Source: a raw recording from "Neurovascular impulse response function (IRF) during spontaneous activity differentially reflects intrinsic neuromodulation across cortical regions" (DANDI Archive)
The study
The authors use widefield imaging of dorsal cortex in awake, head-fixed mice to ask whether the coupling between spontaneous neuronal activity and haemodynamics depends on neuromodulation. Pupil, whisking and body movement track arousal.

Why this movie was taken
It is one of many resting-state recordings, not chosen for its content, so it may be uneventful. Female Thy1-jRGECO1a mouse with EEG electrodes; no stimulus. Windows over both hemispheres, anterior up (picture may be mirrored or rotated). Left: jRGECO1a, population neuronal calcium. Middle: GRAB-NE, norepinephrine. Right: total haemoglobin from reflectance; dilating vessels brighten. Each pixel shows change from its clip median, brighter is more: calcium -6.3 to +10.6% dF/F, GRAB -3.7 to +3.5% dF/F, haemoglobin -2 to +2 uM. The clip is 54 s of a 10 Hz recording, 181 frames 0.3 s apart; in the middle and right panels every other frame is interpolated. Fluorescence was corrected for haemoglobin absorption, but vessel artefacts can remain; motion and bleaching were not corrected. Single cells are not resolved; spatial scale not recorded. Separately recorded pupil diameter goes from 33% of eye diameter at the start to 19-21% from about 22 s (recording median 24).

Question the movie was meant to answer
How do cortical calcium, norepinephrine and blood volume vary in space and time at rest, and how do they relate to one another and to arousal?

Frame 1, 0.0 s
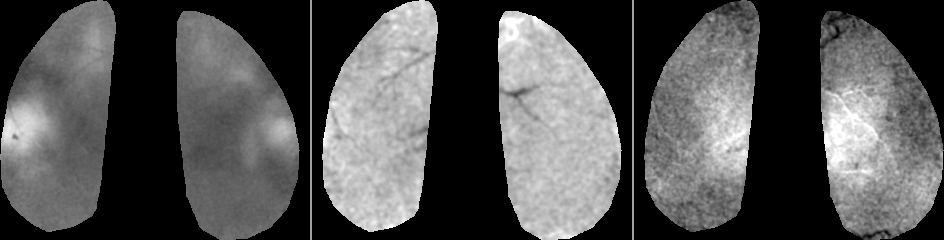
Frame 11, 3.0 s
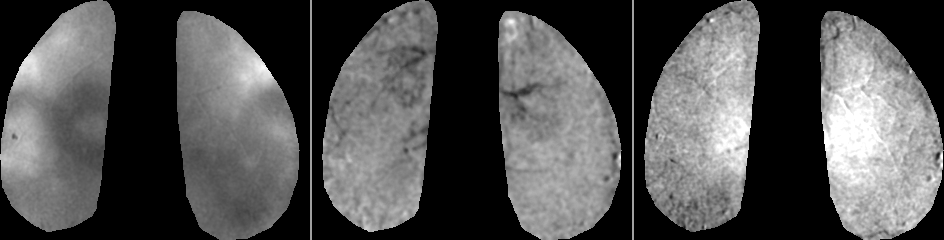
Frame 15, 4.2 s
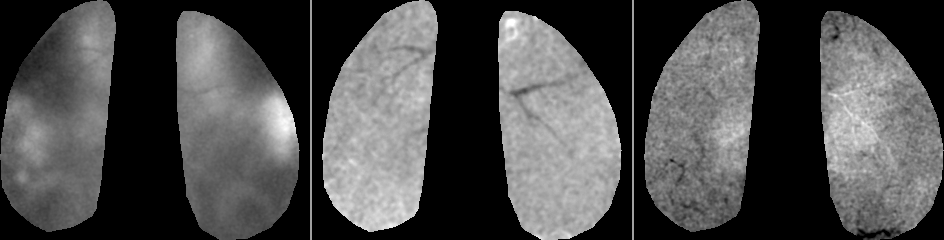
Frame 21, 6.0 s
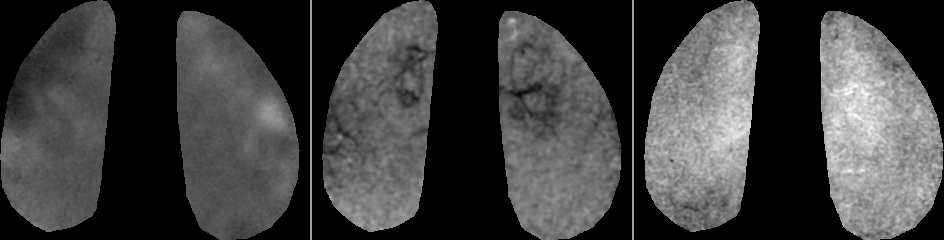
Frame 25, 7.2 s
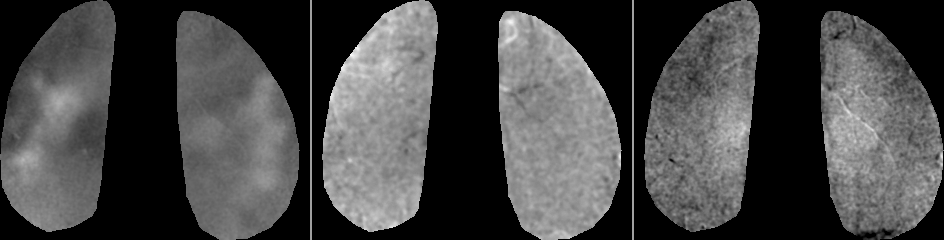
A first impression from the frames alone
Rosette contrast is not a fixed multiple of the surrounding GRAB-NE level, so two signal components may be separable. Seen: GRAB-NE is high almost everywhere at 0.0 and 4.2-4.5 s, yet the rosettes hardly stand out. They stand out clearly at 13.8-14.1 s, when the surround is no higher. Later the surround is low at 33.9, 36.0, 38.4-38.7 and 44.7 s with little rosette contrast, but the rosettes are strongly dark at 27.6, 41.4 and 49.2-54.0 s. This qualifies the earlier reading of a constant 40-55% exaggeration. Inference: one slow or early component (bleaching, baseline shift or broad absorption residue) may not be amplified at sensor-rich sites, while another, perhaps real norepinephrine binding, is. Rosette minus surround could then be a cleaner norepinephrine readout than the cortical mean. The main alternative is axial motion or defocus acting on a structured expression pattern.

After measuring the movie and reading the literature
Blood residue sways norepinephrine-sensor rosette contrast
In one mouse, flower-shaped patches in the cortical norepinephrine images brighten and fade relative to their surroundings largely in step with blood volume, and blood-linked patches of similar kind appear in one mouse whose sensor is designed not to respond to norepinephrine.

The medial rosettes are fixed sites in the green channel of this mouse: the same outlines appear in both its movies. The first reader noticed that their contrast does not simply scale with the surrounding signal. That is right. At 0-4.2 s the surround is high and contrast is between -0.14 and 0.25%; at 13.8-14.4 s the surround is no higher and contrast is 0.57-0.76%. Noise on the contrast is about 0.04%.

What was missing is blood volume. Haemoglobin was raised at 0-4.2 s, low at 13.8-14.4 s and 33.6-39 s, and raised at 27.6, 41.4 and 49-54 s: the moments the reader picked out. With masks drawn wholly from the other movie, adding local haemoglobin to the surround improves held-out prediction in 4 of 4 hemisphere-movies, hugely on the right (0.10 to 0.85 and 0.46 to 0.83) and modestly on the left (0.41 to 0.68 and 0.68 to 0.78). A time trend adds nothing, and the slow decline is amplified at the rosettes too.

Is that term biology or optics? Norepinephrine constricts vessels, so its negative sign does not decide. The correlation is largest at zero lag in 4 of 4, which suits absorption, but finer timing does not help. The mutant sensor is the stronger argument: patches drawn in one half of the clip follow haemoglobin in the other half in 8 of 8 tests, with smaller coefficients than the rosettes. That is one animal. T302 agrees in 4 of 4; T306 in 4 of 8, failing at its anterior patches.

Evidence against a purely local optical residue comes from the left hemisphere, where contralateral haemoglobin predicts better than local in 2 of 2 movies, and where motion proxies explain about as little of the residual as haemoglobin does. Shared noradrenergic and vascular drive is not excluded.

So two components are separable, but with changed roles. The reader expected absorption residue to be the broad, unamplified part; here the blood-linked part is concentrated at the rosettes. Raw rosette-minus-surround is thus more tied to blood, and followed pupil less well than the surround in 4 of 4. A small extra gain survives (0.08-0.32), overlapping the mutant range, so norepinephrine sensitivity is not shown.

The mechanism, a spatially constant correction misfitting sites with different sensor depth or density, is inference: no raw fluorescence was available. Region- and depth-dependent blood contamination of such sensors is already published (PMC12119086). The source paper could not be read. The practical residue is a caution: test local patches in corrected GRAB maps against local haemoglobin before reading them as transmitter release.

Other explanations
1. Real norepinephrine linked to vessel tone makes the non-proportional part (about 0.15, alone or as the larger share). For: right sign; the left term is not local; shared drive is possible. Against: correlation largest at zero lag where constriction should lag; right ring S hardly tracks HbT (-0.20, -0.27); the mutant shows similar patches. The small lead of HbT (about 0.1 s) is NOT evidence: in the mutant, where the cause must be non-NE, the skew is the other way. Not excluded at 0.6 s sampling.
2. A slow bleaching/baseline component not amplified at rosettes (minor, about 0.05). Against: slow gain 1.25-1.60; a time term adds nothing or hurts in 4 of 4 with independent masks. With the earlier masks the second-movie left did gain (0.64 to 0.72).
3. Lateral motion or defocus (about 0.05). Proxies explain 0-0.19 of the residual here and 0.02-0.32 in the second movie; HbT explains 0.77/0.71 on the right but only 0.19/0.12 on the left. GRAB-panel vessel amplitude also correlates with the residual (0.45-0.63). The proxies are built from vessel signals, so this is a weak test; registration of raw images was not possible.
4. Clipping: not the cause.
5. Calcium crosstalk: r of rosette-ring calcium with d 0.08, 0.08, 0.42, -0.09; not excluded for the second-movie left.

COULD THE PROCESSING MAKE IT? The likely cause is itself processing (the authors' haemoglobin correction). Subtracting each pixel's median shifts levels but cannot make the slopes. Interpolated frames were dropped. Taking every 6th frame may alias heartbeat and breathing into both channels, which was not testable here and could contribute to the zero-lag coupling. Each clip is one 54 s excerpt.

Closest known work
Nearest, opened: PMC12119086 (passages). Same: GFP signals from haemodynamic occlusion vary over cortex and depth; widefield GRAB-NE1m responses resembled GFP responses; separate calibration by region and layer is advised. Different: the passages read give no patch-wise test in absorption-corrected maps. What is left as new: only this case, that fixed patches in corrected GRAB-NE maps keep a blood-volume term, so patch-minus-surround is not a cleaner signal.
PMC11177117 (passages). Same: matching wavelengths, 10 Hz, Thy1-jRGECO1a mice, Monte Carlo pathlength correction, neonatal sinus AAV delivery. Different: GRAB-ACh; no patch-wise residuals in the passages read. That dandiset 001543 used this exact correction is inferred.
PMC10592480: search result only, not opened.

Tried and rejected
- 'Slow component is not amplified': not supported.
- 'Rosette minus surround is a cleaner NE readout': not supported for the raw difference. Pupil r at lag 0: 0.19, -0.03, -0.12, -0.16 vs surround 0.55, 0.65, 0.22, 0.27. At +2 s, whisking r 0.56-0.69 vs 0.49-0.82, d being higher on the left and right of this movie (0.67 vs 0.64; 0.56 vs 0.49) and lower in the second; at lag 0 in the second movie d is -0.37 and -0.41 with whisking. 27 bins per movie: weak.
- HbT-coefficient patches in T306: anterior negative patches r -0.05, +0.22 and anterior positive patches r -0.70, -0.35, all failing; posterior negative -0.42, -0.64 and positive 0.90, 0.96 held. Its anterior high-gain patches gave r -0.74 and +0.15.
- The same half-split test over whole hemispheres of this movie: negative patches 4 of 4 (-0.54 to -0.89), positive only 2 of 4 (0.69, 0.11, -0.09, -0.51).
- Localising the left effect to left HbT: failed.
- Sub-sample lag as evidence for optics: dropped.
- A first timing script crashed and was rerun.

